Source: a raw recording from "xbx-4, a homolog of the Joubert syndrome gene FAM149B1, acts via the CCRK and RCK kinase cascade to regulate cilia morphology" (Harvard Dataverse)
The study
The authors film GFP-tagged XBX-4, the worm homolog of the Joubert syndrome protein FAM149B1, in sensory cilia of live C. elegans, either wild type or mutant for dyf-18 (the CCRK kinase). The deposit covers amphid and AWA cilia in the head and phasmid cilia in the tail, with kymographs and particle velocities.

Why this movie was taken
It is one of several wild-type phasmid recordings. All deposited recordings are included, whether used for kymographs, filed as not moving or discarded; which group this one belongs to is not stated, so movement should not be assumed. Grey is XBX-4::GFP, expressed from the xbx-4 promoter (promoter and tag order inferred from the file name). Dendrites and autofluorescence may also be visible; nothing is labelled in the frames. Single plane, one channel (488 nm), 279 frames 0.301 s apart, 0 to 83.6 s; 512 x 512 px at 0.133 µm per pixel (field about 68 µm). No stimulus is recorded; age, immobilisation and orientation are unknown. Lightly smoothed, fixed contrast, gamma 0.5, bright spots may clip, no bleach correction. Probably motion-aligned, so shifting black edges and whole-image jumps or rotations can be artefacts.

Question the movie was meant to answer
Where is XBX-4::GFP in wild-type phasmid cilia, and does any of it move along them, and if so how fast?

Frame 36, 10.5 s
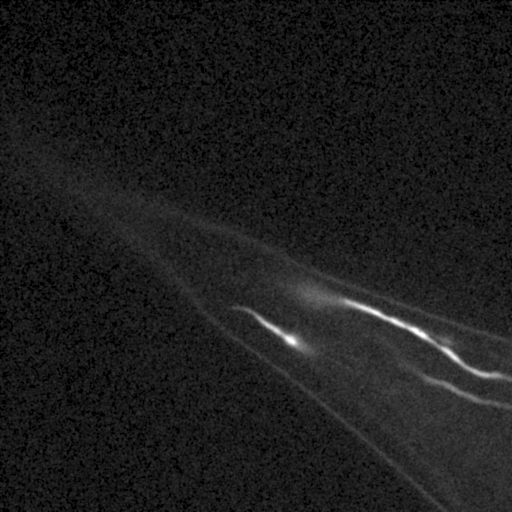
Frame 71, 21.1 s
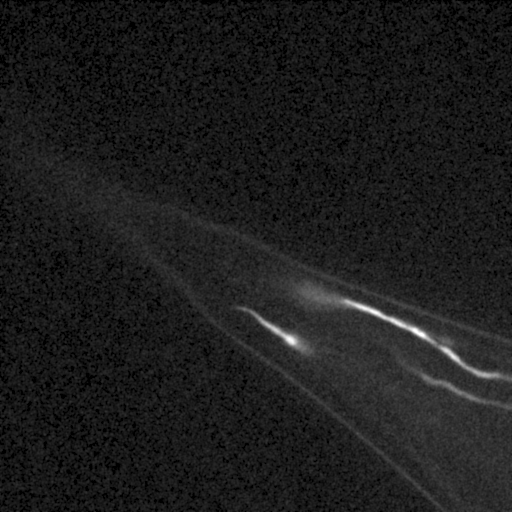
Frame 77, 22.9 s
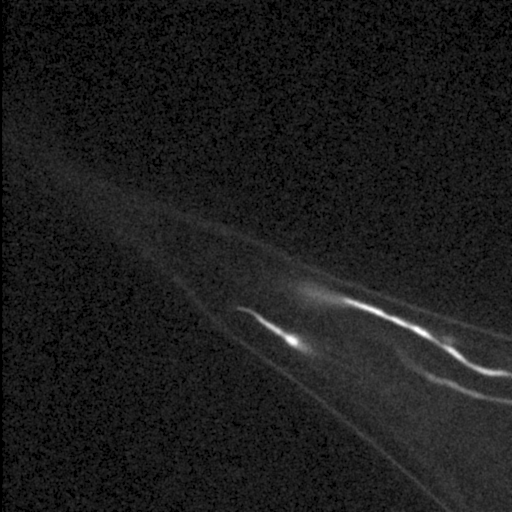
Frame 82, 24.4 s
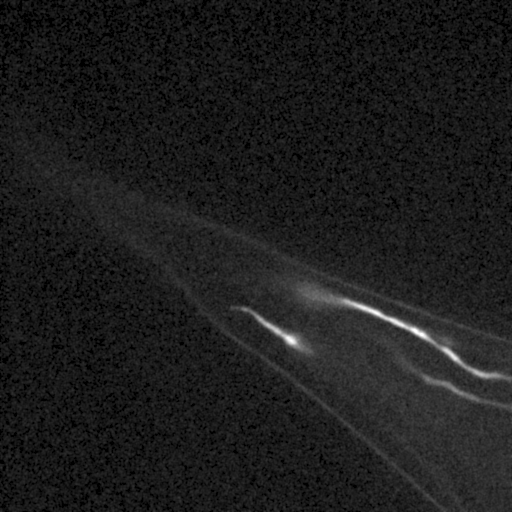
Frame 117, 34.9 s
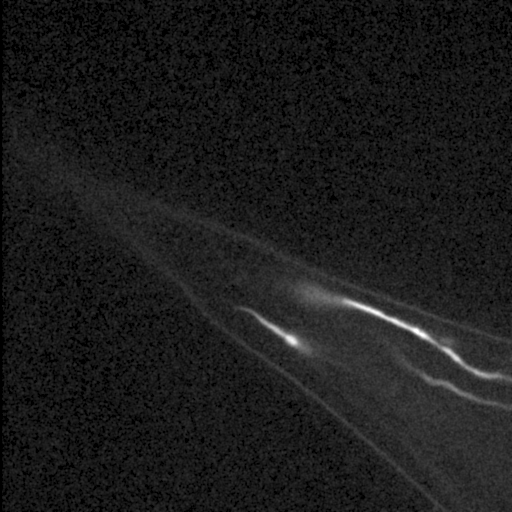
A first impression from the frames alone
A small moving fraction of XBX-4 on two tipward trains of different speed. My notes trace two faint tipward trains. One ran at about 1.1 to 1.35 µm/s (13.8 to 17 s), with a dimmer gap moving in parallel behind it. The other ran at about 0.75 to 0.95 µm/s (24.7 to 29.6 s). They stood only about 10% and 7% above the resident signal and cannot be seen by eye in the contact sheets. A train could have crossed the cilium 6 to 12 times in the recording, so visible XBX-4 loading looks sporadic. Both speeds fit kinesin-2 IFT (established elsewhere). By inference, XBX-4 may load onto only some trains or in low copy number. The speed difference could reflect PHA and PHB cilia overlapping in projection, or different stretches of shaft. With two trains, chance variation is equally possible.

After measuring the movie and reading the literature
Faint XBX-4 movement toward one cilium's tip
In one wild-type worm tail cilium, a faint part of the protein XBX-4 probably moves toward the tip at roughly 0.85 micrometres per second in about half or more of the recording, but the evidence is modest, and neither two different speeds nor rare, sporadic loading is established.

The tests that would settle this, an IFT marker in a second colour and bleaching of the resident XBX-4, cannot be run on this deposit. What can be said is that a faint tipward movement is probably present on this one cilium, and that neither two speeds nor sporadic loading is established.

I straightened the cilium and made linearised kymographs. At the reader's frames there is a bright streak with a parallel dim gap behind it, and a second bright streak, standing 4-6% from the resident signal over 4.7 µm. Taken singly they are weak. Against a null that keeps temporal correlation and has no preferred direction, only the second streak passes, and one headward streak scores nearly as high. My earlier frame-shuffled null was too lenient.

The collective signal is better. Tipward exceeds headward variance at 0.85 µm/s with p about 0.01, in 11 of 14 blocks of twenty frames, though only 3 of 14 pass individually and two of those contain the reported events. The asymmetry remains after frame 105 (p 0.007 at 0.85 µm/s, 0.023 over a wider band), is absent in frames 1-40, and does not depend on registration. The control is imperfect: one of three dendrite segments shows an equally significant asymmetry, in the opposite anatomical direction.

Two trains plus a gap injected at the reported places leave the rest of the movie quieter than observed (1.4 against 2.95), so movement is probably not limited to them. Some of that excess has no direction, since headward variance is raised too. Random-train simulations also predict positive skew that is not seen. Frequency is therefore unresolved.

On speed, the two events differ even on the same distal stretch (1.0-1.25 against 0.7-0.95 µm/s). Yet identical injected trains differ that much in 30-42% of pairs. Error is enough, and a real difference is not excluded. Pooled speed appears to rise along the shaft (0.70 to 1.05 µm/s), as reported for IFT in these neurons.

Repeats are thin. At this speed 0 of 5 other movies are significant. At slower speed wt_195 is clear, one wt_221 cilium is borderline, wt_223 shows none, and 1 of 2 dyf-18 movies shows it.

That IFT carries XBX-4 is inferred from speed, direction and position. The deposit says the authors quantified XBX-4::GFP movement in phasmid cilia; the paper could not be read. The movement is thus the source's own subject, and little is left as new.

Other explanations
1. Sporadic loading, a few clear trains in 84 s (reader): not excluded. Two trains alone, or two plus a gap, fail to give the variance outside their window, but 2 of the 3 individually significant blocks contain the reported events, and frames 1-40 and 105-162 are empty. Uneven loading about 40%; exactly two trains about 10%.
2. Two real speeds (PHA/PHB overlap or different motors): cannot tell. Position along the shaft is not a full explanation: on the same distal stretch event 1 fits 1.0-1.25 and event 2 0.7-0.95 µm/s, ranges that do not overlap. But two identical injected 0.9 µm/s trains differ by 0.3 µm/s or more in 30-42% of pairs on that stretch, so measurement error suffices. About 15%.
3. Noise plus direction filtering: any Fourier-filtered picture of this movie streaks both ways. Individually most traces could be this; for the ensemble p about 0.01, with an imperfect control. About 20%.
4. Residual motion or registration: unregistered data agree. About 5%.
5. Headward (retrograde) movement also present: headward variance at 1.1 µm/s is 2.42 vs 1.70±0.2 in tip-only simulations built on frame shuffles, but maximum headward scores in the 0.6-1.1 band are ordinary (p 0.6). Not established.

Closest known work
Nearest opened: PMC11043347 (passages), single-molecule IFT in the same PHA/PHB cilia; anterograde speed is low in the transition zone and rises as OSM-3 replaces kinesin-II. Same neurons; differs in imaging motors, IFT-dynein and tubulin, not XBX-4.

PMC8692433 (source; not openable): by its deposit record, the same protein and cilia, velocities quantified.

PMC8789290 (passages): in Chlamydomonas, cargo adapters are distributed stochastically on IFT trains, rare in full-length flagella. Same idea as sporadic loading; other protein and organism, two-colour evidence that is lacking here.

PMC5331336 (passages): direction-filtered kymographs of IFT dynein in C. elegans cilia, retrograde about 1.7 µm/s. Different protein.

PMC13126320 and PMC9391949 (passages): xbx-4 behaviour and kinase genetics; no XBX-4 transport measurement in the passages returned.

Left as new: nothing firm; only an uncalibrated suggestion about how often XBX-4 rides.

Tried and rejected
Frame shuffling as the only null: it overstates significance, so it was replaced by direction-symmetric surrogates. My first reading that the stream runs throughout the movie: narrowed, since frames 1-40 and 105-162 show none. My first reading that position on the shaft explains the two speeds: withdrawn, since the events also differ on the same distal stretch, though within error. Single traces from Fourier-filtered kymographs: streaks both ways. Wild type versus dyf-18 speed: short tracks, drift in wt_221 and only 1 of 2 dyf-18 movies significant, so no claim. Train rate: only a model-dependent 0.15-0.7/s.

Not run because the data do not allow it: two-colour imaging with an IFT marker, bleaching of the resident pool, PHA- or PHB-specific expression.

Processing: gamma and smoothing were supplied with the movie. Smoothing correlates neighbouring pixels, which the surrogates preserve. Clipping affects the basal pool rather than the shaft (shaft mean at most 0.45 of full scale). A single plane cannot exclude signal entering or leaving focus or two overlapping cilia.

